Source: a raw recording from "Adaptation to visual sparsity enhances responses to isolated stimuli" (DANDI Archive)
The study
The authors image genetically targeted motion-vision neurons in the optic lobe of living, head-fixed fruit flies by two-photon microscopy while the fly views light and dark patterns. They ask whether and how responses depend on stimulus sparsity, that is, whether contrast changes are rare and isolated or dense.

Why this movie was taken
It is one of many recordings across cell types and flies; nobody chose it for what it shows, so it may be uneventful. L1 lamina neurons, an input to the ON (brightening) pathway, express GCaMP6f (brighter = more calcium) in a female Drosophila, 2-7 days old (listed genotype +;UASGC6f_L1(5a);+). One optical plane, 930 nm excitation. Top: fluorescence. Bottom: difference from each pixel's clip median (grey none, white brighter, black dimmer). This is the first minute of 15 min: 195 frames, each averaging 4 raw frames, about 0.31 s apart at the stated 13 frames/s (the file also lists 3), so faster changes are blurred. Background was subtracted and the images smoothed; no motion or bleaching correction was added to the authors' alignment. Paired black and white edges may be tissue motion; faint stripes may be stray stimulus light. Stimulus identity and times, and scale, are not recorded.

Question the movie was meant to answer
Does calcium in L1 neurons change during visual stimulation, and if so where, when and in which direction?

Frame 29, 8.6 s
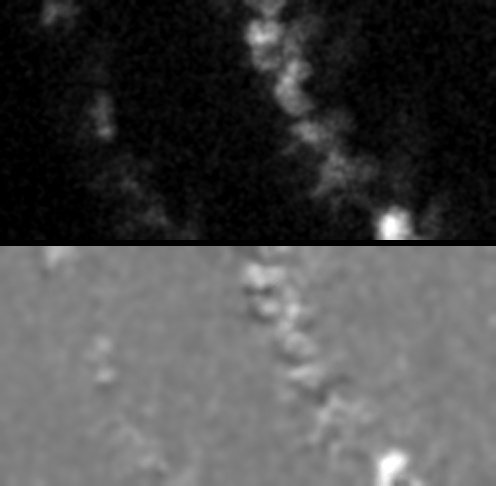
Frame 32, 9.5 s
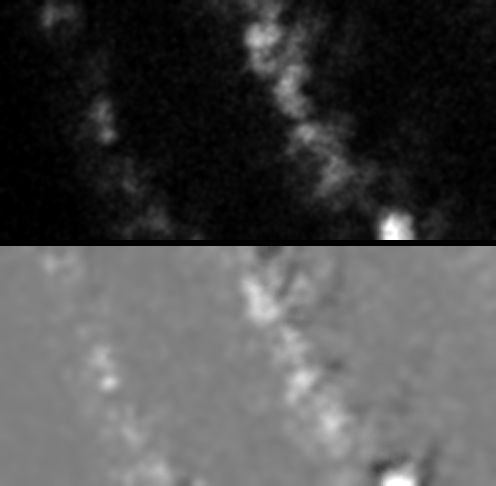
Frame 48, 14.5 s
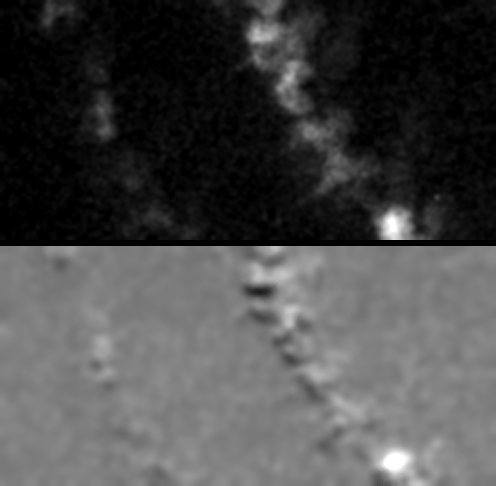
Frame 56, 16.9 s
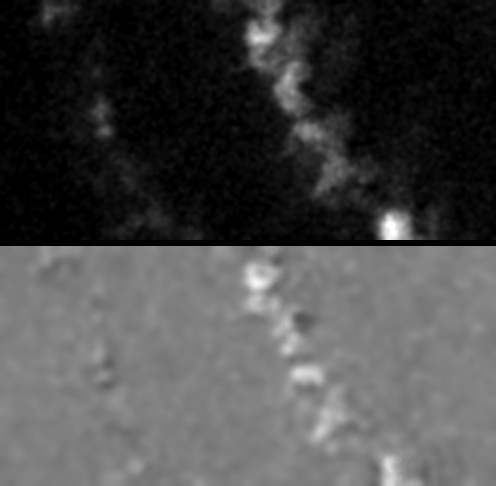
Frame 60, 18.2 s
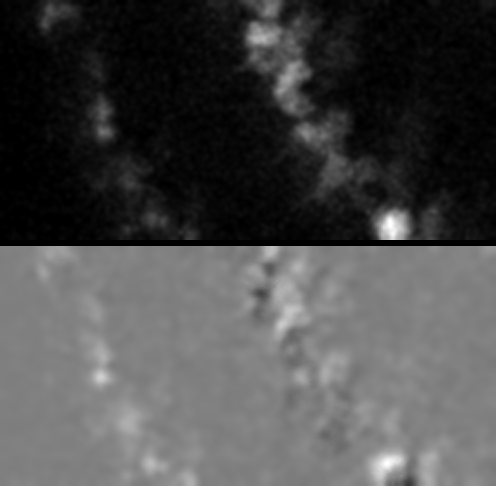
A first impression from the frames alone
One row of L1 terminals follows the inferred light-dark cycles while the brighter row stays almost silent. Seen: across six cycles the parallel row is about 23% of its median dimmer in phases of high background photon noise, while the main chain differs by under 1%. The notes report the same split in a second L1 fly. Known: L1 loses calcium in light and regains it in darkness, and L1 signals have been recorded in both M1 and M5. Inference: if the rows are two arbors of the same columns, calcium may be handled separately in each compartment. Duller alternatives are columns that do not view the screen, saturated or high-baseline sensor, glial or off-target label, or strong out-of-focus background diluting dF/F in the main chain.

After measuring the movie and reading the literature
Bright L1 row barely follows light; fainter row does
In two recordings of fly motion-vision neurons, probably from two flies, calcium signal in a fainter row of nerve endings fell in 7 of 7 light phases each time, while a brighter parallel row changed several-fold less; why is untested.

The tests that would decide the cause could not be run: no traced L1 axon, red marker or sensor-range control exists in these files. What follows separates the seen split from its untested cause.

L1 is a lamina neuron whose calcium falls when light comes on; its axon ends in medulla layers M1 and M5 (PMC6845231). This plane shows a bright row and a parallel row about a third as bright.

Seen: photon noise marks seven brighter phases in frames 14-57; the first reader counted six. The fainter row dims in 7 of 7, by 51 +/- 6 raw units or 16%. Three of its four ROIs fall 18-34%; the top one only 4%, in 5 of 7 cycles. The bright row changes by +0.6 +/- 4.6 units, with 0 of 4 ROIs responding clearly. The same measure in the steady epoch scatters by 2.5%, so this movie alone cannot exclude a bright-row change near 5%. Displacement is equal in both phases, and averaging or background subtraction treat both rows alike.

It repeats. In the second movie with the same train, the fainter row falls 25% in 7 of 7 cycles and 5 of 5 ROIs; the bright row falls 1.2%, a gain of 0.05 (0.01-0.09), or 0.10 (0.03-0.18) in absolute units. In a third, without flashes, the bright row copies fast changes at 0.13 of the gain, r=0.89. It is attenuated, not silent. The second and third movies look like one field, so I count two flies.

Inferred: thin fibres seen in the second movie run from the bright row towards the fainter one. With the spacing, this suggests bright = M1 and fainter = M5 arbors of overlapping columns. Simple dilution is disfavoured because absolute change collapses too.

A generally silent M1 conflicts with published L1 responses there (PMC8967382), and PMC6845231 recorded both layers during flashes; their relative sizes could not be seen. I favour a high resting signal compressing the bright row (about 40%), then true compartment-specific calcium (22%) and off-target cells or glia (22%). One bright unit that rose 35% speaks against uniform saturation, although its uneven rise and small shift suggest movement contributes.

The source paper could not be opened; its abstract does not mention layers. The practical message is that in these recordings the row chosen decides whether L1 appears to respond.

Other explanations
1. True compartment-specific calcium handling in one L1 cell (about 22%). For: joining fibres; absolute as well as fractional change is reduced (other2 ratio 0.10 [0.03-0.18]). Against: M1 responses are published; no traced cell.

2. Off-target cells or glia dominating the bright row (about 22%). For: several bright units are large, round and soma-like; the blob does not respond. Against: thin fibres leave the row; it weakly copies other3 events.

3. Different columns, bright-row ones not viewing the screen (about 9%). For: oblique plane; Ketkar 2022 discards off-screen ROIs; the weak top ROI in main (-4.3%) shows position can matter. Against: 0 of 9 bright-row ROIs in two movies falls more than 3% while 8 of 9 fainter ones fall 14% or more; fibres connect the rows in other2.

4. Additive non-responding light alone (about 5%). Against: it would preserve absolute change, which is instead +0.6 v -51 and -6.6 v -69.

5. Motion, stray light, background subtraction or averaging (about 2%). Averaging 4 frames, cropping and background subtraction act equally on both rows and cannot make the split; averaging could hide changes faster than 0.3 s in either. Focus drift limits bright-row precision in main.

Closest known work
Nearest: PMC6845231 (Molina-Obando 2019; opened, passages read). Same: L1 calcium to full-field flashes recorded separately in M1 (n=6 [99]) and M5 (n=6 [103]), Fig. 2G,H by caption. Different: a picrotoxin test; no M1/M5 imbalance is described in the passages read. Figure and source table not seen, so a difference may already be plotted there. Left as possibly new: only the several-fold difference in gain between the two rows.

PMC8967382 (Ketkar 2022; opened, passages read): L1 terminals in M1 respond negatively to light increments with GCaMP6f; off-screen ROIs discarded. Same sign; contradicts a generally silent M1.

PMC13211874 (C2/C3; opened, passages read): weaker responses in proximal medulla layers; a layer difference in other cells, opposite direction.

PMC7485980 (opened, passages read): serotonin raises L1 calcium; no layer comparison in passages read.

PMC5435463, PMC5737883 (opened, passages read): background only.

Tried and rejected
Motion correction and regression on displacement: no change. Circular-shift shuffle inside the flash train: did not separate, periodic stimulus; replaced by the same estimator on the steady epoch. Injected steps in a check only calibrate a linear estimate. Claim of 'ten or more times less' from my first draft: withdrawn, because main has a 2.5% null SD and other2's absolute ratio reaches 0.18. 'All ROIs alike': withdrawn, top ROI in main is weak. Additive dilution alone: disfavoured. Saturation of the whole bright row: weakened, not excluded. Other2 and other3 as separate flies: rejected as likely the same field. Main v other2: shifted correlation 0.50, not obviously the same field.

